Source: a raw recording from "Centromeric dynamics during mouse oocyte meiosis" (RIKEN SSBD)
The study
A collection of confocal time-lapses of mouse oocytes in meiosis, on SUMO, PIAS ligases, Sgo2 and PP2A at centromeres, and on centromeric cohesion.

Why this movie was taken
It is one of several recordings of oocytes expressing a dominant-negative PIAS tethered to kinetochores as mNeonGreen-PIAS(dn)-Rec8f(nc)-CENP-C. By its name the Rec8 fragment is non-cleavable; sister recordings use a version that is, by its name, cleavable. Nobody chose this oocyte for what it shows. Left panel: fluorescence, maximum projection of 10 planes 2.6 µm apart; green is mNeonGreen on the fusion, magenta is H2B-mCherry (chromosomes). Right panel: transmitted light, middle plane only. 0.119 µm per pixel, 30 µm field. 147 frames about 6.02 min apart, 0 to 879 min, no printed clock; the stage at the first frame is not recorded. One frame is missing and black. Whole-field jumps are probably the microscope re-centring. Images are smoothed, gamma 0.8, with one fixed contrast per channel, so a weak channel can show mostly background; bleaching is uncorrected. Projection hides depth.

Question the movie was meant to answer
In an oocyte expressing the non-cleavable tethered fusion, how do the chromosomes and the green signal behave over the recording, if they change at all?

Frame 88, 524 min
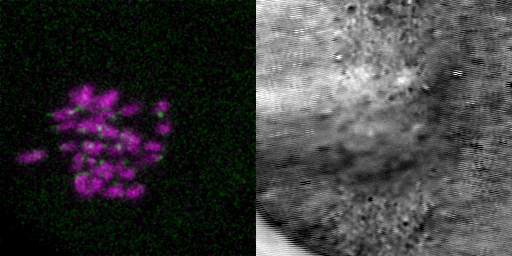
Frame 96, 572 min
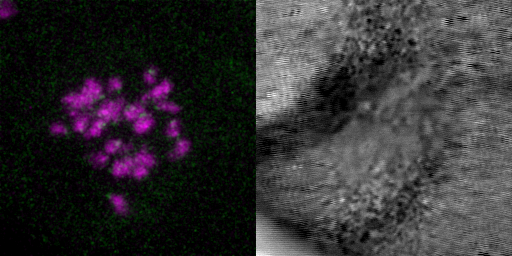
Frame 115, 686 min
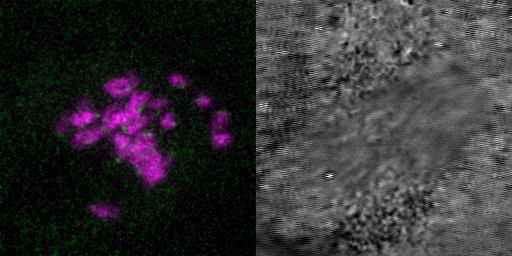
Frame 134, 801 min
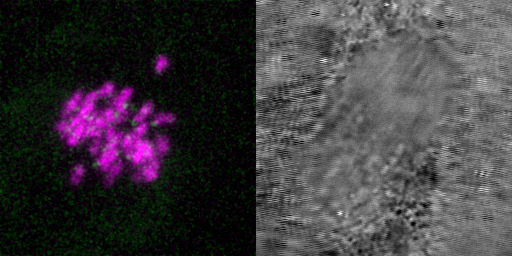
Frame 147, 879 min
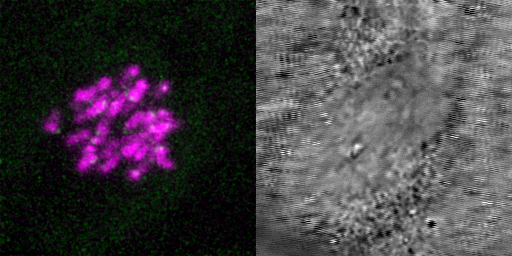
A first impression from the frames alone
Meiosis II outliers look like single sister chromatids, suggesting centromeric cohesion is lost after anaphase I. In the frames, many small isolated bodies stand apart from the set. By the earlier measurements, most hold about 2-4% of the set's H2B, against about 6% for isolated bivalents; five were under 3% at 650 min, and some show one resolvable fusion focus. A set of 20 sister pairs would average 5% per body. Established knowledge: centromeric Rec8 protected by Sgo2-PP2A normally holds sisters together until anaphase II. Inference: a non-cleavable PIAS(dn) that stays at kinetochores beyond anaphase I could impair SUMO-dependent protection of that cohesion between the divisions. The construct pair seems designed to separate an effect before anaphase from one after it. Homologues pair and separate here, and the apparent defect appears only afterward, which fits a post-anaphase role. Small chromosomes straying, or dimming between planes 2.6 µm apart, could mimic single sisters.

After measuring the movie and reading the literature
Stray pieces look like prematurely separated sister chromatids
After the first meiotic division in this mouse egg, most chromosome pieces that stray from the group carry about half the DNA signal expected of a joined sister pair, so they are probably single sisters that came apart too early, an effect already reported when the same pathway is blocked.

The deciding tests cannot be done on these recordings: no kinetochores can be counted, and no egg at the same stage with a cleavable or inactive tether is available among the five movies opened. What follows is about the size of stray bodies in one egg. Its cause is untested here.

In a normal mouse egg the first meiotic division separates homologous chromosomes, while the two sisters of each chromosome stay joined until fertilisation. A joined pair should carry, on average, one twentieth of the egg's H2B signal, and a single sister one fortieth. Bivalents in the same movie measured 6.1% (202 body-frames; isolated ones run above the mean). After the division the isolated bodies measured 2.8% (188 body-frames, 105 below 3%), with less than half the projected area. Six bodies at or below 3.06% stand apart at frame 116, five below 3% at frame 109, and seven at or below 3.62% at frame 100. By recalled chromosome sizes, joined pairs could supply only one to three that small.

Several measurements go the other way. Stray bodies are dimmer than bivalents, and the recording sampled planes 2.6 µm apart, so projection could have lost part of their signal. Keeping only bright bodies raises the median to 3.3-3.4% and cuts the share below 3% to 41 of 109. That still lies near half of the bivalent value, with the same small area, but it makes small joined chromosomes harder to dismiss body by body. Overlap in the main mass biases the other way, inflating each stray's percentage. The green foci are too weak to count, and no pair was watched splitting.

The repeats are weak. L4 shows small strays, up to three at once, but only 11 of 37 bright ones are below 3%. L17 has usually one at a time, and 1 of 16 bright ones below 3%; that needs no cohesion loss. In the cleavable group, two eggs never divided and the third recording follows the polar body, whose bodies are mostly pair-sized but not in its earliest frames.

I put single sisters in this egg at about 78%. The likely cause is known: PMC12436617 states that SUMO and PIAS are required for pericentromeric cohesin maintenance after anaphase I, citing Ding and colleagues 2018, whose title gives the same conclusion. That paper is very probably the source, with this movie named for its Figure 4A-C; I could not open it. The first reader's observation holds and its interpretation is partly supported. Nothing here is left as new.

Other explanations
(1) Dimming between planes 2.6 µm apart, alone or with small dyads. For: stray bodies are dim (0.73 against 1.04) and the share below 3% falls from 56% to 38% with the brightness cut. Against: bright bodies still centre on 3.27-3.43% with small areas. Single thin chromatids would also look dim, so brightness does not separate the two. About 12%.
(2) Small dyads straying preferentially. For: chr16-19 dyads would be 2.3-3.7%. Against: five to seven such bodies at once exceed the one to three allowed by recalled karyotype. Sufficient for L17. About 6% here.
(3) Normal dyads on a disordered spindle, with other measurement bias. For: the L30 polar body gives 3.7% in its earliest frames. Against: it gives 5.9-6.9% later. About 4%.
(4) Real single sisters from overexpression, imaging toxicity, or weak cohesion before anaphase I. No PIAS-inactive tether is among these movies. Against: bivalents are intact in meiosis I, and the published conclusion. About 20% of the cause question.

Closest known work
Nearest opened: PMC12436617 (passages). Same: states, citing Ding 2018, that SUMO and PIAS are required for pericentromeric cohesin maintenance after anaphase I, and itself shows single chromatids in meiosis II. Differs: its own cause is unrestrained separase (S1121A). 
Ding et al. 2018 Curr Biol: not opened, no PMC copy found; same conclusion and apparently the same data. 
PMC9858517 (passages): Rec8 Trim-Away in metaphase II eggs gives live scattering of single chromatids, many returning; same look, different cause. 
PMC12618256 (passages): REC8 degradation in meiosis I gives separated chromatids in metaphase II; same outcome, different cause. 
PMC8629431 (passages; no SUMO passage seen): centromeric REC8 cleavage and loss of protection. 
PMC10172491 (passages): SUMO at centromeres; no oocyte cohesion result in the passages seen. 
PMC5612927 and PMC5454377: abstracts only. 
Left as new: nothing beyond a per-body H2B estimate for one oocyte.

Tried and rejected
Fusion foci per body: mostly undetected. Absolute H2B: set totals change through meiosis II (1865 at frame 78, 4038 at 147), so fractions were used. Brightness cut: weakens the main result and removes most of L17's. Eight simultaneous bodies at frame 100: cut to seven, one being a dim left-edge body that may be polar body. L30 polar body as a clean pair-sized control: weakened, since it is threshold-sensitive (4.3-5.8%) and low early. Cleavable L45 and L29 as meiosis II controls: no division. L58 and L3 not opened (five-movie limit).

